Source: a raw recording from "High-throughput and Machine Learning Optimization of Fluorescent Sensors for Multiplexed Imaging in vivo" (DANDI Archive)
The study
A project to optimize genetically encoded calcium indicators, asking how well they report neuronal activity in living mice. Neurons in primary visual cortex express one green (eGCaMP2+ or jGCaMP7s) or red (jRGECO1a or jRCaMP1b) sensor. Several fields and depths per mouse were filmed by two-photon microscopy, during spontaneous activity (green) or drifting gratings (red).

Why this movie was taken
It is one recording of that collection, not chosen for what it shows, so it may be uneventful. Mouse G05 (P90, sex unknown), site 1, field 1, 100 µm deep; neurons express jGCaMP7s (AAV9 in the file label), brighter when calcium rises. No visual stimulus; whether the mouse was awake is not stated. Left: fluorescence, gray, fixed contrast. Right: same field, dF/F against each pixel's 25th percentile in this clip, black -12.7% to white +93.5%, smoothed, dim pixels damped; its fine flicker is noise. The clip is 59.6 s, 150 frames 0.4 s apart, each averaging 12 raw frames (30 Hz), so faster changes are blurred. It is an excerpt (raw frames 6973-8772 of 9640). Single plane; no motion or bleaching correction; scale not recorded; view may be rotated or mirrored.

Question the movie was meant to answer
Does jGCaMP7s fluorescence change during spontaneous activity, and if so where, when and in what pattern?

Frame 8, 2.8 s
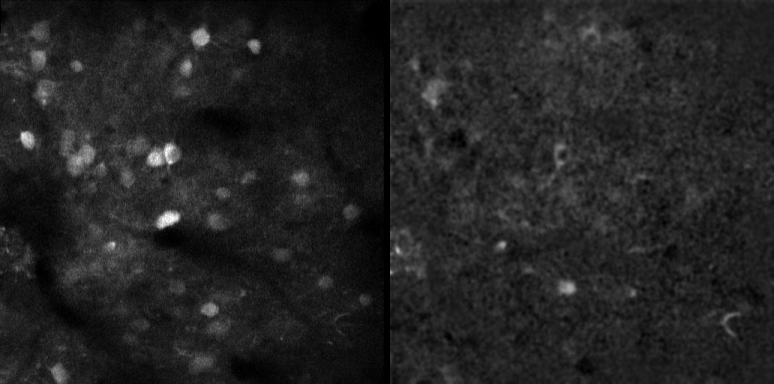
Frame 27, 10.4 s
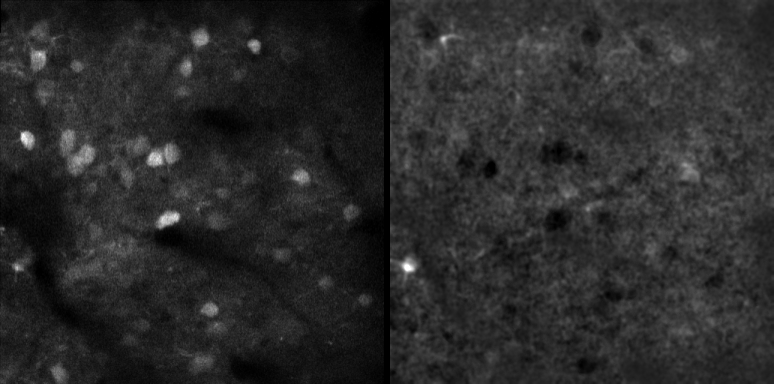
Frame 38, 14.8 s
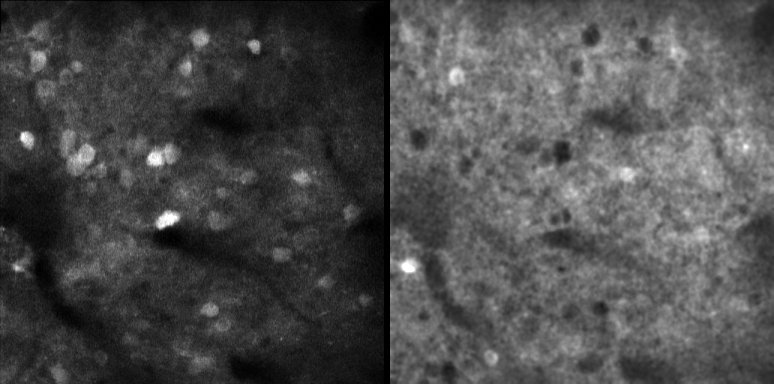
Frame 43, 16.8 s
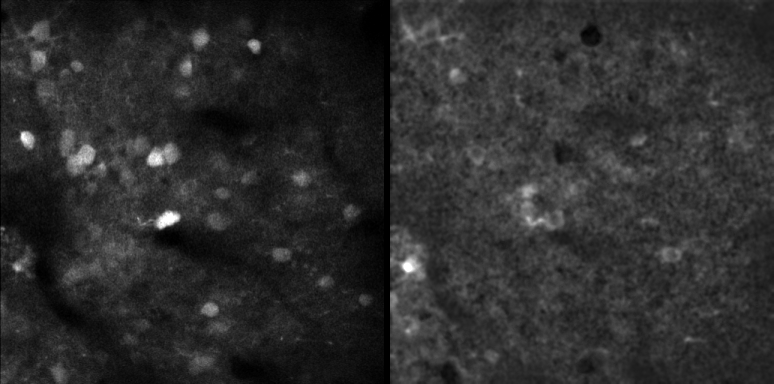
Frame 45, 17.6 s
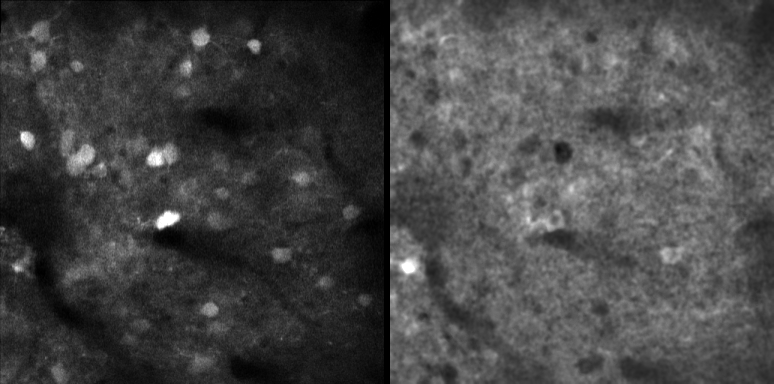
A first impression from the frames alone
Arbor signal comes seconds before a body event lasting more than 20 s. Seen: fine speckled processes beside the left vessel are raised around 2.8-3.2 s and have faded by 4.8 s. The body in the same place then climbs from about 7.2 s, stays intense through several volleys and fades until roughly 34 s. It largely ignores the volley timing. Established knowledge: astrocyte calcium events can last many seconds and often involve processes as well as the soma, while jGCaMP7s decay alone is much shorter than this. Inference: an off-target perivascular astrocyte, or a superficial interneuron with a dense local arbor firing persistently. An unhealthy cell is also possible. That the arbor belongs to this body is assumed from proximity.

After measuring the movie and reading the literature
Long glow of one perivascular cell, partly volley-locked
One small branched cell beside a blood vessel glowed for roughly half a minute after a nearby speck flashed, but it jumped with 6 of 14 waves of surrounding activity more strongly than its surroundings can explain and glowed again with no earlier flash, so this clip neither identifies the cell nor shows a process-to-body sequence.

The deciding tests, an astrocyte marker, a z-stack and the 30 Hz full recording, were not available, so cell class is untested.

One small, irregular, branched cell lies against a vessel at the left edge, with a limb on the vessel side, thin processes and a mesh of fine processes above it. The first reader saw the mesh flash, then the body glow for more than 20 s.

Both signals are real. A speck in the mesh peaks at 2.4-2.8 s and is mostly gone by 5-6 s; mesh and vessel limb exceed neuropil then, the lower process does not. The body climbs from about 7 s, peaks at 18.4 s near threefold dF/F, has a half-width of 16 s and is near baseline by 38 s. In-plane motion, clipping and repeated frames do not explain it; axial motion was not measurable. Averaging 12 frames cannot create a 16 s event but hides rises faster than 0.4 s; the excerpt limits the sequence to two large body events.

Two parts of the description weaken. The body does not ignore the volleys: its changes follow the field at zero lag, and its step exceeds twice the surround in 6 of 14 automatically detected volleys. Against that, 4 of 14 give less than the surround. Gain is 2.34 while raised and 1.17 when quiet; none of 447 similar spots reaches 2.34, and locking survives subtraction at the quiet gain though not at twice the surround. One climb, at 8.4-8.8 s, is off-volley. The order is also weak: the body rose with the first volley before the speck peaked, and its event at 54-57 s had no arbor lead, so 1 of 2. Chance is about 1.7% per random place and 5 s window, with 158 event sites to choose from.

Long events are not special here: 7 of 147 sites in this clip and 23 of 313 in two sister jGCaMP7s movies exceed 10 s, none of 92 in three eGCaMP2+ movies, where animal and sensor both differ. Of the 7 here, 6 track volleys, one only marginally.

Repeated neuronal firing summed by a slow sensor is the simplest inference (about 60%). An astrocyte (about 20%) is suggested by shape, vessel contact and smooth decline; a slow, small widening of the vessel beside it is inconclusive. Process-to-soma spread is established in identified astrocytes, and long induced firing in neurogliaform cells. The record does not mention this event, and no matching source paper was found. What remains is one ambiguous cell, not a new phenomenon.

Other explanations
1. Off-target astrocyte, processes before soma (about 20%). For: shape, vessel contact, speck peak 4-5 s before the main climb, 4 of 14 volleys without a step, somatic activity outlasting processes as in PMC11089000; the vessel width next to the body drifts from about 20.3 to 22-23 px between 0 and 48 s. Against: zero-lag steps; body already up at 1.2 s; no lead in the second event; the vessel drift is gradual, continues after the body fades, and at y290 x50 is only 24.0 to about 25.5 px; at y310 x70 width rises at 40-52 s, after the event. Width is a crude half-depth measure.
2. Two overlapping sources, a slow cell plus neuronal signal through it (about 13%). For: smooth envelope plus steps. Against: body gain above all 447 comparison spots.
3. Unhealthy or overloaded cell (about 5%). For: long elevation in AAV-labelled tissue. Against: return to baseline at 38-52 s and a second event.
4. Motion, focus or display artefact (about 2%). Against: visible in raw fluorescence, shift at most 0.15 px, no duplicates. Axial motion was not measurable.
Chance lead: a speck this strong within about 21 px in a 5 s window occurs at about 1.7% of random place-times; 158 event sites were found in this clip, so a reader picking from them could meet one by chance.

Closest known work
Nearest: PMC11089000, opened by keyword: identified hippocampal astrocytes, calcium moves from distal processes to soma over seconds, with somatic activation outlasting processes by tens of seconds at high arousal. Same: order and duration. Differs: many identified cells, hippocampus, state measured. Left as new here: nothing established, only one unidentified cell with a lead in 1 of 2 events.
PMC11649242, opened: cortical astrocytes, arborization 11.1 s v soma 13.2 s after stimulus; SR101-identified, evoked.
PMC10278990, opened: processes before soma during locomotion, somatosensory cortex.
PMC5524333, opened: V1 astrocytes, rises over 5 s during locomotion.
PMC3952511, opened: neurogliaform cells in upper somatosensory cortex fire persistently 35.7 +/- 10.9 s in vivo. Same: duration, depth; differs: current-induced, electrical recording, anesthetized.
PMC10060165, opened by keyword: slow GCaMP variants have slower kinetics; no jGCaMP7s half-decay returned.
PMC11265795, abstract opening only: aberrant AAV-synapsin calcium microwaves in hippocampus.
PMC5519671, abstract opening only: astrocyte network coupled to UP states, so volley coupling alone does not exclude glia.

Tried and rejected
Fitted neuropil subtraction removes volley-locked signal by construction; replaced by annulus steps and quiet-gain subtraction. Hand-picked volleys gave 5 of 8 steps over 2; replaced by 14 automatic ones. Exponential deconvolution does not discriminate. Tail decay constant unstable between windows (13.8 v 59 s). Vessel width inconclusive. A suspected similar stellate cell in rec_16245575 (y72 x28) was nearly flat over time. Could not be run: 30 Hz step rise, full 9640-frame recording, z-stack, astrocyte marker.

